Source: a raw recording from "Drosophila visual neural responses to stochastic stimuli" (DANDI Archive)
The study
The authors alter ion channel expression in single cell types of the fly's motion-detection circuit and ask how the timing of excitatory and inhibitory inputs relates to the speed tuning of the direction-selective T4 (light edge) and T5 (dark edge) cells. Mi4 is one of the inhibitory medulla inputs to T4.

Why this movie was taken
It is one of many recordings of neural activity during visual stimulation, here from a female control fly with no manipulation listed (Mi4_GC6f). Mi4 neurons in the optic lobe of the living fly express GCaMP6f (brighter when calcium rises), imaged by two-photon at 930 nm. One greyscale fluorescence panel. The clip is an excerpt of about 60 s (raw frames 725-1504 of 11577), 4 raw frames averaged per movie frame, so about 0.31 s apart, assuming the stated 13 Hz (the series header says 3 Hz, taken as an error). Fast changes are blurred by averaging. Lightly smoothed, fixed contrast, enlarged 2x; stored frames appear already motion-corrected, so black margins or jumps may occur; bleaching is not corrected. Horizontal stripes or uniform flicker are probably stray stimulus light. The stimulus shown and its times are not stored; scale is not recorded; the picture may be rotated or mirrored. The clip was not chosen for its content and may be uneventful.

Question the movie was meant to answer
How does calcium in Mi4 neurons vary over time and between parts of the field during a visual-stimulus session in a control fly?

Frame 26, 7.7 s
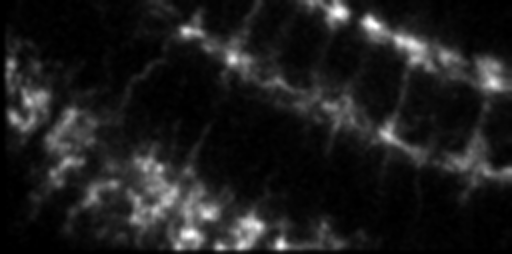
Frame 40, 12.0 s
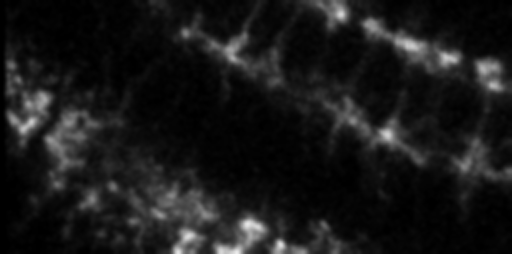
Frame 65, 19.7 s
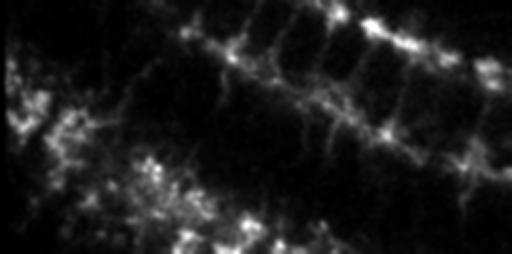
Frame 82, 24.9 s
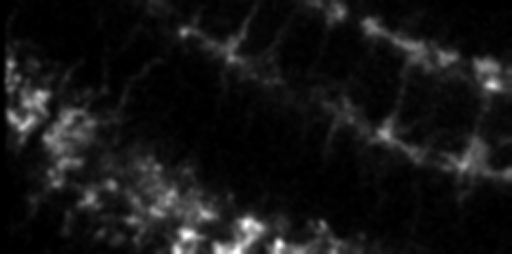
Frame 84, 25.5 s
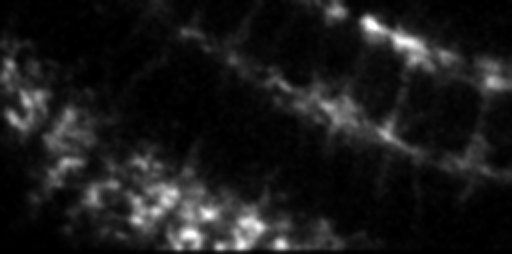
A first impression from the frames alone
The end column does not fit the retinotopic order of its neighbours. Seen: the end branch point lies at one end of the row, yet in the sweeps at 4.0-5.2 and 43.1-44.6 s, which start on its side, it flares about 2 s after the front has moved away. In the sweeps at 24.9-26.2 and 35.1-36.3 s it flares in the order its position predicts. Known: medulla columns map visual space. Inference: its receptive field may be displaced off the line sampled by the other columns, so one axis preserves the apparent order and another inverts it. That could arise from an oblique section, a curved edge of the medulla, a wide-field or misplaced cell, or an end structure belonging to a deeper column. A delayed or rebound response is less likely because the flare also precedes sweeps.

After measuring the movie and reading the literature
One edge column sees a displaced visual spot
In one fly, a single cell-like structure at the end of an otherwise orderly row in the visual brain responded as if it looked at a spot well to the side of its neighbours' line of view, and one fixed spot explained its timing in all six stimulus passes seen; why it is displaced is not known.

What could not be tested comes first: there is no stimulus log, noise map or z-stack, so neither the angle nor the cause of the displacement can be established, and the source paper could not be read.

Medulla columns map visual space, so a moving bar or edge should light a row of Mi4 arbors in order. In this clip the row does so six times. One structure at the left end of the star-shaped band does not: it flares at frames 21-22, 43, 89-90, 111-112, 148-149 and 170, 2.6-3.2 times above baseline, with image shifts of at most 0.4 px. Its order is wrong in four of six sweeps and right in two, as the first reader said. The reader's three axes are two: sweeps E and F repeat A and B about 127 frames later, so the six sweeps are four directions.

Eleven reference structures, chosen for clear responses, each fit one place in visual space with 0.25-frame error. The end structure, kept out of the timing fit, fits one place with residuals below 0.4 frame. Forcing it onto its neighbours' line leaves 5 frames of error. Three timing rules, two reference sets and four sub-regions all put it 6.5-6.8 frames off the line, with residuals up to 0.51. That is about 7 columns, but 4.5-10 given unknown speeds and spacing. Its neurite shares the field.

Evidence against a wider claim: 10 of 23 reference regions do not fit a fixed position under any given rule, and the nearest process, c2down, fits under only one rule. A second displaced site in the lower layer fails the same check. One other control fly shows a weak reversal at the end of its lower band (p = 0.017 at a place picked afterwards); four other movies are not testable. So the claim is one structure, one fly, six of six sweeps.

A rebound cannot come first in half the sweeps, and a flash would not mirror the sweeps or spare other structures. Averaging four raw frames blurs timing to 0.3 s but cannot shift arrivals by 1.5 s with opposite signs. A single plane can, however, present a folded or oblique part of the medulla as a neighbour, which is the leading ordinary cause; an off-lattice marginal column and a screen corner remain.

The nearest paper opened is an EM eye map in which column rows are not straight and one boundary Mi1 was off the grid. What is left is a single functional example under a Mi4 label: a new case of a known kind.

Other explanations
1. Separate flash or global event: <3%. No other strongly responding structure flares at all six times; the flares mirror about the sweeps' pair centres.
2. Delayed, rebound or trailing-edge response: <2%. About 5 frames after the sweep in 3 of 6, about 5 before in 3 of 6.
3. Motion or focus: <2%. Shifts <=0.4 px; 1 of 6 flares (169-170) is next to a left-edge dip.
4. Wide-field cell: about 3%. One position peak on each axis.
5. Smooth curve of the section through a continuous map: possible but steep for one or two column spacings; the column count is uncertain (4.5-10).
6. Screen corner or misaligned panels: possible, untestable without stimulus files.
7. Reflected light: unlikely, as L3 and L4 respond directly near the expected position.
8. Data processing: averaging 4 raw frames limits timing to about 0.3 s and cannot make a 1.5-2 s shift of opposite sign in opposite sweeps. Single-plane imaging hides depth and could present a distant or folded cell as a neighbour; this is the leading ordinary cause. The 60 s excerpt limits the count to six sweeps. Stored motion correction is not a likely source.

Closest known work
Nearest: PMC12488493 (opened, passages read): EM and microCT map of medulla columns to viewing directions. Same: columnar retinotopy; rows of Mi1 'not generally straight'; peripheral columns unmatched; one Mi1 near the neuropil boundary left out because its centre was 'off the grid' despite complete morphology. Differs: anatomy, Mi1 rather than Mi4, no functional receptive field for that cell. What is left as new: a functional measurement, in one living fly, of one Mi4-labelled structure off its row's line; whether it is the same kind of cell is not shown.
PMC8371135 (opened, passages read): receptive fields of T5 inputs; Tm9 receptive-field variability. No displaced column in the passages read.
PMC6823504 (opened, passages read): Mi1 imaging with a panoramic screen and about 13 Hz frames; full-field stimuli, no retinotopic map.
PMC6797552, PMC5582866, PMC6917495: search openings only, not opened.

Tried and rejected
- Three stimulus axes: rejected; E/F repeat A/B.
- Position on the row line: rejected, RMS 5.0 frames.
- Flash, rebound, trailing edge, image shift: rejected.
- c2down as an on-row neighbour: on the row (perpendicular -0.5) by the first rule only; poorly fitted by the other two. The earlier statement that the adjacent process stays on the row is weakened; c3 is the nearest secure neighbour.
- L2 as a second displaced site: matched filter p 0.0057 for the pooled ROI, but L2a and L2b fail the fit under all three rules and L2c fits under one; not accepted.
- U1 and c2up sharing the field: brighten at only some of the six times; c2up fails every fit.
- In-plane terminal of the end cell: none shares its field at all six events.
- 127-frame stimulus period in other movies: no clear repeat.
- '7-8 columns' as a firm number: widened to 4.5-10.

